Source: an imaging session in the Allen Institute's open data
# Running sets how much visual cortex fires; eye position largely sets which cells do

When this mouse ran, the excitatory cells of its visual cortex became about twice as active. They also seemed to change what they preferred. Some cells that had answered a picture at rest fell silent, and others took their place. It looked as if the cortex kept one code for rest and another for running.

Most of that exchange can be traced to the eye. At nearly every run the eye jumped a little to one side, so the same picture fell on a different part of the retina. Now and then the mouse ran without moving its eye, or sat still with the eye left aside, and those moments separate the two influences. The amount of activity followed the legs. The identity of the active cells mostly followed the eye.

The session also shows two effects of the recent past. A separate set of cells fires for a few tenths of a second after each picture vanishes, probably in answer to its disappearance. And the response to a returning picture reflects how long it has been away, over a minute or more.

## The circuit and the experiment

The primary visual cortex, V1, holds a map of the retina in which each cell responds to a small patch of the scene. It feeds a ring of higher visual areas, among them the lateromedial (LM), anterolateral (AL) and anteromedial (AM) areas. Their cells generally pool over larger patches, so they might be expected to care less about exactly where a picture falls.

Two-photon calcium imaging followed 987 excitatory cells at once in a four-month-old male mouse: 354 in V1, 280 in LM, 186 in AL and 167 in AM. They lay about 170 and 270 micrometres below the surface, in AM only at the deeper level. "Activity" here means the summed size of brief calcium events, an indirect measure that favours bursts of spikes.

The mouse had been trained to lick when a flashed picture changed. On this day it only watched, head fixed on a running wheel, with no rewards. It had met these eight photographs in just one earlier session. For an hour a picture appeared for a quarter of a second every three quarters of a second, typically a dozen times before another replaced it. There were 353 changes and 199 skipped flashes. Five minutes of grey screen came before and after, and ten repeats of a short film ended the session.

Fluorescence in every area began to rise within a tenth of a second of each flash. The code was sparse. Although 702 cells (71%) distinguished among the pictures, the typical one produced an event on only 8% of the flashes of its favourite. In the resting mouse, about 2.5% of cells were active on any flash. Together the cells still identified the picture on 96% of single flashes.

## The eye moves with nearly every run, and cells notice

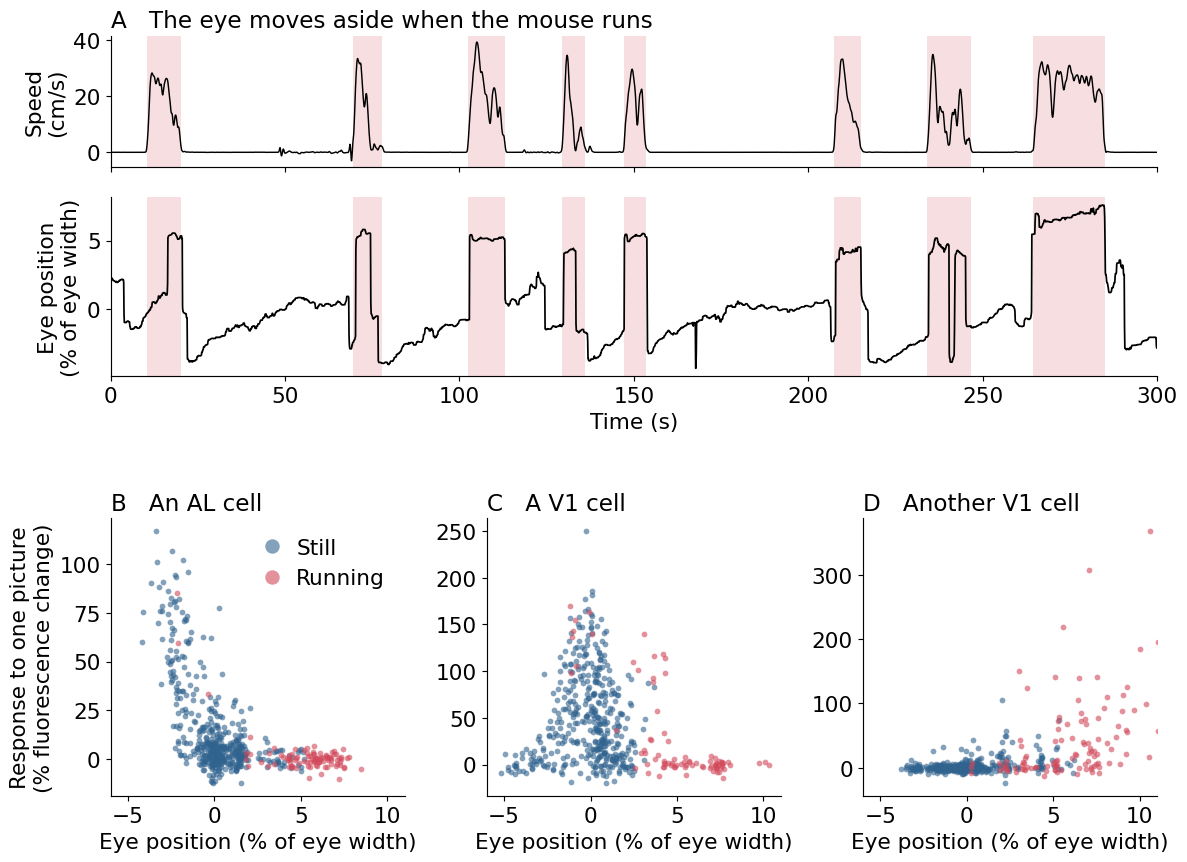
The mouse ran during 17% of the flashes, in 58 bouts that typically lasted 11 seconds (shaded in panel A). In 56 of them the eye moved the same way, by about 5% of the width of the eye opening. That is very roughly 5 to 10 degrees, though the camera was not calibrated. The eye usually jumped back as the run ended, and sometimes overshot and crept home over tens of seconds.

Single cells were very sensitive to these shifts. Each dot in panels B to D is one flash of one picture. The AL cell answered mainly when the eye lay on the side opposite to its running position. The first V1 cell answered within a narrow central range, whether the mouse was running or not. The second V1 cell answered mainly when the eye was aside. Judged by the wheel alone, the first two would be called suppressed by running and the third excited by it.

These are especially clear examples of a general pattern. In the 176 most reliably driven cells, the picture sequence predicted 14% of the flash-to-flash variation in response. Knowing running speed and pupil size raised that to 17%, whereas knowing eye position raised it to 21%. Eye position was the better guide for 80% of these cells, and its advantage was just as common when the mouse sat still.

The likely mechanism is that an edge or texture slides into or out of the cell's patch of the scene. If so, the best eye position should depend on the picture, and largely it did. Among 68 cells that answered two pictures, the effect of eye position repeated well for the same picture (correlation about 0.8) and poorly across pictures (0.2 to 0.3). The small shared part leaves room for a true eye-position signal.

## The legs set the amount, the eye most of the membership

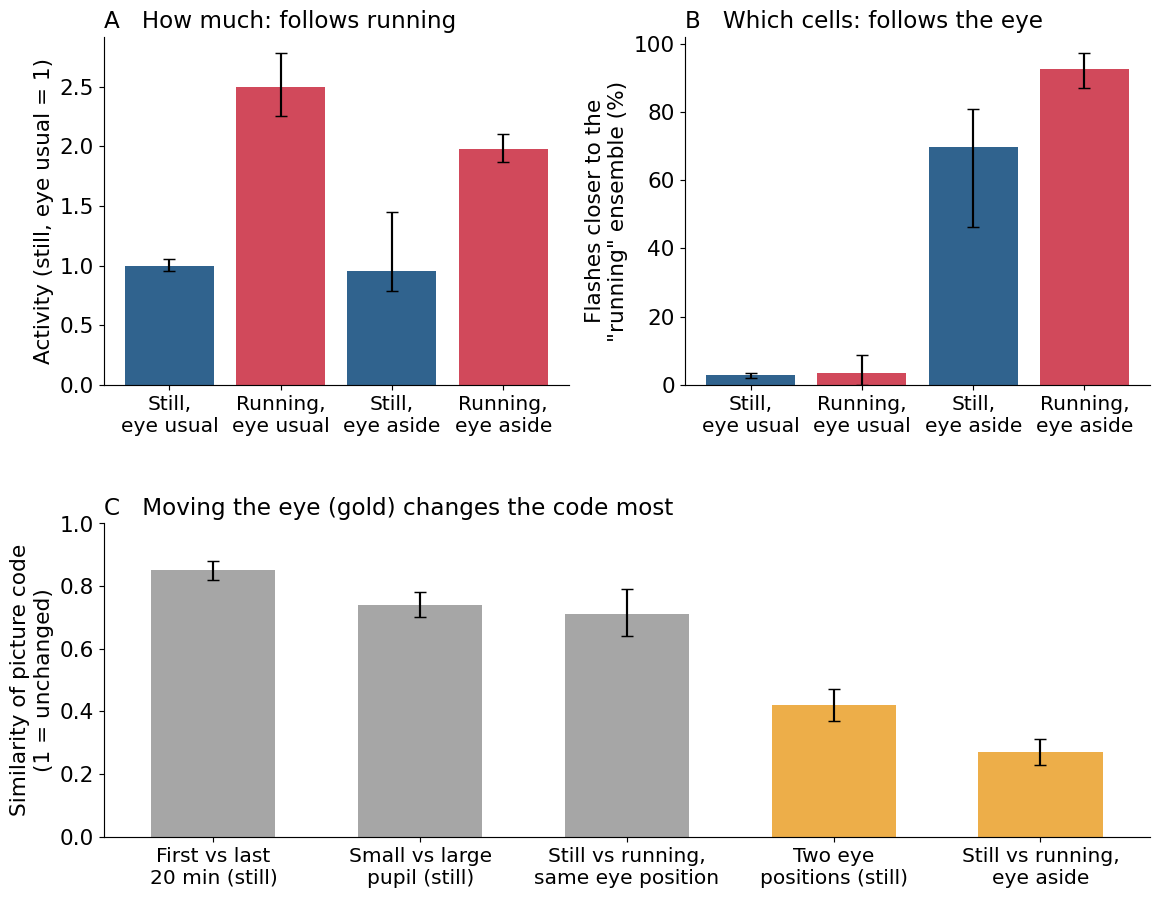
Each picture had a resting ensemble, the cells it drove in the still mouse with the eye in its usual place. It also had a running ensemble, the cells it drove during runs with the eye aside. Two rarer conditions show what makes the difference (panels A and B; error bars are 95% intervals).

On 84 flashes the mouse ran with its eye in the usual place. Activity was 2.5 times the resting level, yet only 4% of these flashes looked more like the running ensemble than the resting one. Running had amplified the resting cells, along with the background around them.

On 99 flashes the mouse sat still with its eye aside. On average activity stayed at the resting level (0.96 times), yet 70% of these flashes looked more like the running ensemble. More than half came from a single 44-second pause. The remainder gave a similar figure, 61%, though with more activity, about 1.4 times the resting level. For comparison, ordinary rest gave 3% and ordinary running 93%.

The rise in activity behaved like a switch. It was 2.2-fold at 0.5 to 2 centimetres per second, mostly as runs began or ended, and 2.2-fold above 20. It appeared in every area and at both depths, ranging from 1.8 to 3.2-fold. A wide pupil was not enough: when the still mouse had pupils as large as in running, activity was only 9% higher and the resting ensemble stayed in place.

Not all of this rise is a stronger visual response. Activity also roughly doubled during the minute or so of running on the grey screen, and the step in fluorescence caused by each flash grew by only about a fifth. Nor is the division of labour perfect. Flashes that directly followed an eye jump in the still mouse drew twice the usual activity, perhaps because the retinal image was fresh or because the mouse was fidgeting. Eye jumps do not explain the running effect, however, which remained 2.1-fold when the eye had been steady for three seconds.

Movement of the brain is an unlikely cause of the exchange of cells, although movement in depth was not measured. The tissue shifted sideways by 3 to 4 micrometres during runs whether or not the eye moved, but the ensemble switched only with the eye.

Other work shows that locomotion raises visual responses in mouse V1. One proposed route runs through inhibitory cells that silence other inhibitory cells, although recordings of those cells suggest that this is not the whole story (Pakan and colleagues, 2016). No inhibitory cells were imaged here. The simplest reading is that a widespread signal tied to movement lifts activity broadly, while the retina decides which cells stand out.

## An hour changes the code less than a glance does

Panel C above compares picture preferences across the whole population, giving weakly and strongly active cells equal weight. The scale allows for trial-to-trial noise, so 1 means unchanged and 0 means unrelated. Between the first and last twenty minutes, in the still mouse, similarity was 0.85. Between two resting eye positions, 4.5% of an eye width apart, it was only 0.42. Splitting the same flashes by a time-shifted record of the eye never gave less than 0.94. Running with the eye aside brought similarity down to 0.27.

State did matter in its own right. Running versus rest at the same eye position gave 0.71. A large versus a small pupil gave 0.74, but pupils were larger late in the hour, and within the same ten minutes the figure was about 0.85. Arousal may therefore reshape the code somewhat, or else pupil size alters the retinal image.

Single cells told the same story. Strongly responding cells kept their favourite picture from early to late in 67% of cases, against 75% for two equally small samples of early flashes. From rest to running with the eye aside they kept it in 46% of cases, against 83% for two samples of rest. What changed with time was chiefly strength. Resting activity was 1.6 times its session average in the first two minutes and had settled by about ten, perhaps as these nearly new pictures became familiar again.

Higher areas were only partly protected from the eye. Across the two resting eye positions, similarity was 0.31 in V1, 0.54 in LM and 0.59 in AM, as larger receptive fields would predict. AL broke the pattern, at 0.35. Each area may have been viewing a different part of the pictures, so this ranking is tentative.

The picture itself was never lost. A readout fitted to the resting cells was right on 97% of resting flashes and 98% of running flashes with the eye in place, falling to 66–69% with the eye aside. A readout fitted to all conditions scored at least 94% in each. A downstream cell could thus recognise a picture by pooling both ensembles. Changes of behavioural state are known to be able to pass for drift in visual codes (Sadeh and Clopath, 2022). In this mouse, eye position was the larger influence.

## A second set of cells fires after the picture has gone

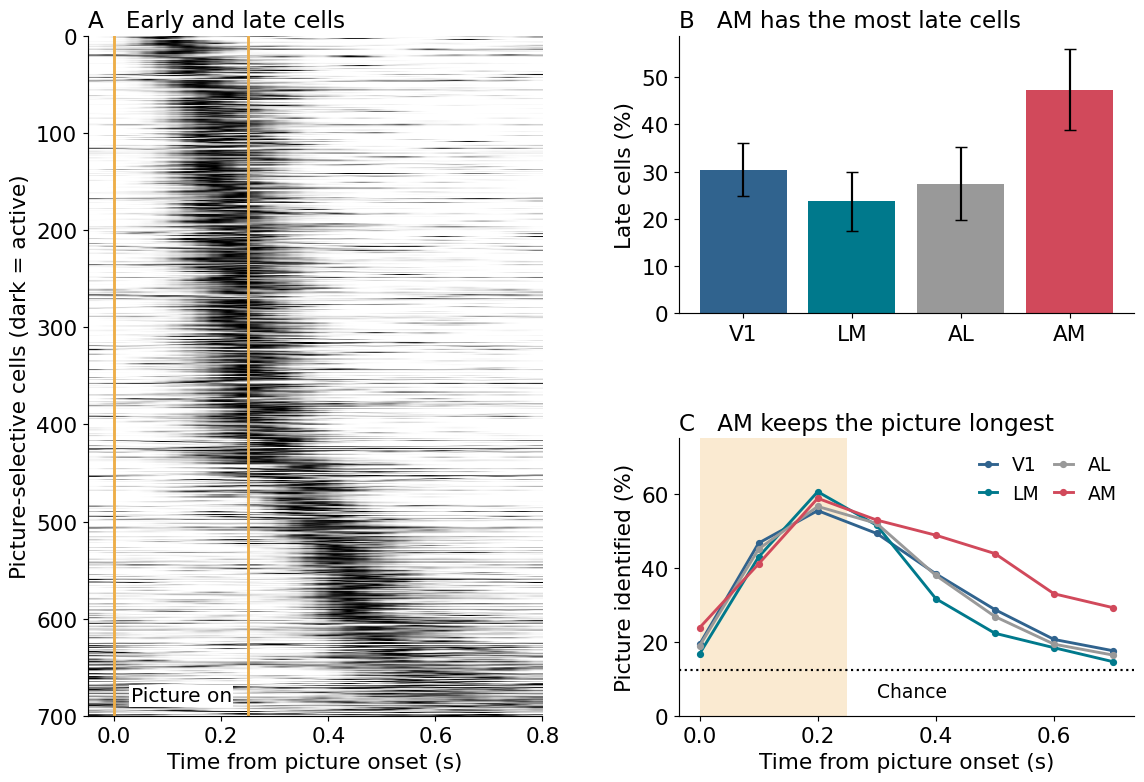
Of the 702 selective cells, 220 (31%) were more active in the grey interval after their favourite picture than during it. These late cells typically peaked 0.46 seconds after picture onset, about 0.2 seconds after it disappeared. Early cells peaked at 0.24 seconds. Timing was a dependable trait: 93% of cells fell in the same class in two separate halves of the flashes.

The late activity was a new pattern, with a similarity of only 0.11 to the early one. It identified the picture on 69% of flashes, but a readout fitted to the early pattern managed only about 30% on it, where chance is 12.5%. Slow decay of the calcium indicator cannot produce this, since in more than 100 cells fluorescence clearly climbed after the picture had gone.

AM stood out. Late cells made up 47% of its selective cells, against 24–30% in the other areas. With equal numbers of cells, the four areas identified the picture about equally well at 0.2 seconds (55–61%). At 0.5 seconds AM still scored 44%, while the others had dropped to 22–29%. This rests on one field of view in AM, whose cells also gave more events than most.

The late signal faded quickly. During a skipped flash, the preceding picture could be recovered only 22% of the time, and overall activity sank to about its grey-screen level. Just 24 cells became more active, against about ten expected by chance, and a third to a half of them were in AM. Electrical recordings in this task likewise found no distinct response to omissions in visual cortex (Nitzan and Buzsáki, 2025).

Responses that follow a stimulus and carry its identity are known from V1 of anaesthetised cats (Nikolić and colleagues, 2009). The late cells here peaked about as long after the picture vanished as the early cells did after it appeared. So they are most simply read as answering the return to grey, which reverses the local contrast change, or as rebounding from picture-specific inhibition. Neither requires a stored picture, though with every flash the same length a delayed response to its onset cannot be excluded. Their longer reach in AM could come from stronger recurrent excitation, but that is a guess.

## The response to a change depends on how long the picture was away

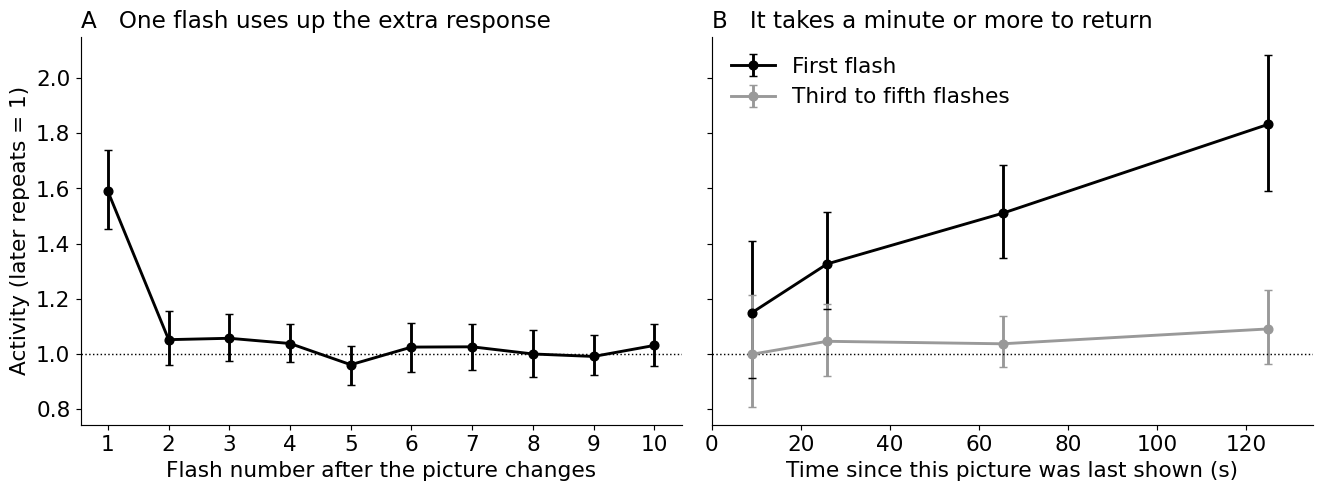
In the still mouse, the first flash of a different picture drew about 1.6 times the activity of later repeats, although nothing was at stake. The excess was gone by the second flash (1.05 times). Running scaled the whole response without altering this ratio: changes drew 3.5 times the resting repeat level, and repeats 2.2 times.

A pure change detector would respond equally to every change. These cells did not. A picture that came back within 15 seconds of its last showing drew only 1.15 times the repeat level, not reliably more than a repeat. The figure was 1.33 after 15 to 40 seconds, 1.51 after 40 to 90 seconds and 1.83 after longer absences. Later flashes of the same picture showed no such dependence.

Single changes varied widely, and the correlation across 261 of them was a modest 0.25. It survived allowance for picture identity, time in the session, pupil size and eye position, and it had the same sign in every area and depth. There was also a smaller, faster recovery. After a skipped flash, which gave the cells an extra three quarters of a second of grey, total activity was only about 1.1 times the repeat level, but the early part of the response was 1.3 times, against 1.8 after a change.

So part of the response is spent in one flash and, after a series of repeats, takes a minute or more to return in full. Longer absences also held more intervening pictures, so either could be what counts. Mouse V1 is known to respond more strongly to stimuli that have been rare (Tring and colleagues, 2023). Synapses that weaken quickly and recover slowly would produce this pattern, as would slowly fading inhibition specific to each picture. Either would mark what has not been seen lately, without any need for the cortex to predict the next flash.

## Few cells respond to nothing

Only 118 cells showed neither a picture preference nor activity timed to the flashes. The film reliably drove 53 of them. That left 65 cells, 7% of the total, whose events bore no detectable relation to anything shown, and 20 of these became more active with running.

Indifference to the eight pictures said little about whether a cell was visual. The film drove 45% of picture-selective cells and 41% of the rest. The 65 remaining cells had half the event rate of the others (0.9 against 1.9 per minute) and signals about half as large relative to noise, so some may simply have been too faint. Indeed, a third or more showed a weak picture preference in their fluorescence, though part of that may be light from surrounding tissue. Others may prefer a feature that never crossed their patch of retina. Cells that never fire are largely invisible to this method, so the truly silent fraction is unknown.

## Neighbours do not share their favourite pictures

Cells 20 to 50 micrometres apart had the same favourite picture 12% of the time. The figure was 14% for cells more than 200 micrometres apart, 13% for cells nearly above one another at the two depths, and 13% for cells in different areas. Chance is about one in eight. Shared flash-to-flash fluctuations were small and fell with distance, with correlations of 0.019 between neighbours, 0.011 between distant cells and 0.007 across areas. Rare events tend to understate such sharing, and fluorescence gave 0.06, 0.04 and 0.03. The comparison leaves out cells whose signals might have leaked into a neighbour or the other depth, at most 137. Leaving them out barely altered the results on eye position or late cells.

This intermingling matches the well-known lack of feature columns in rodent visual cortex. Every small patch of cortex holds cells with many different preferences, so when the image slides, the cells that take over probably lie among those that fall silent.

## How far this reaches

This is one session in one mouse, and the eye movements were the animal's own. The flashes that separate running from eye position are few. Receptive fields were not mapped, so the retinal explanation remains an inference. It makes a direct prediction: shifting the pictures a few degrees in front of a still mouse should call up the running ensembles at resting strength, and moving the pictures along with the eye should leave running with mainly its effect on the amount of activity.

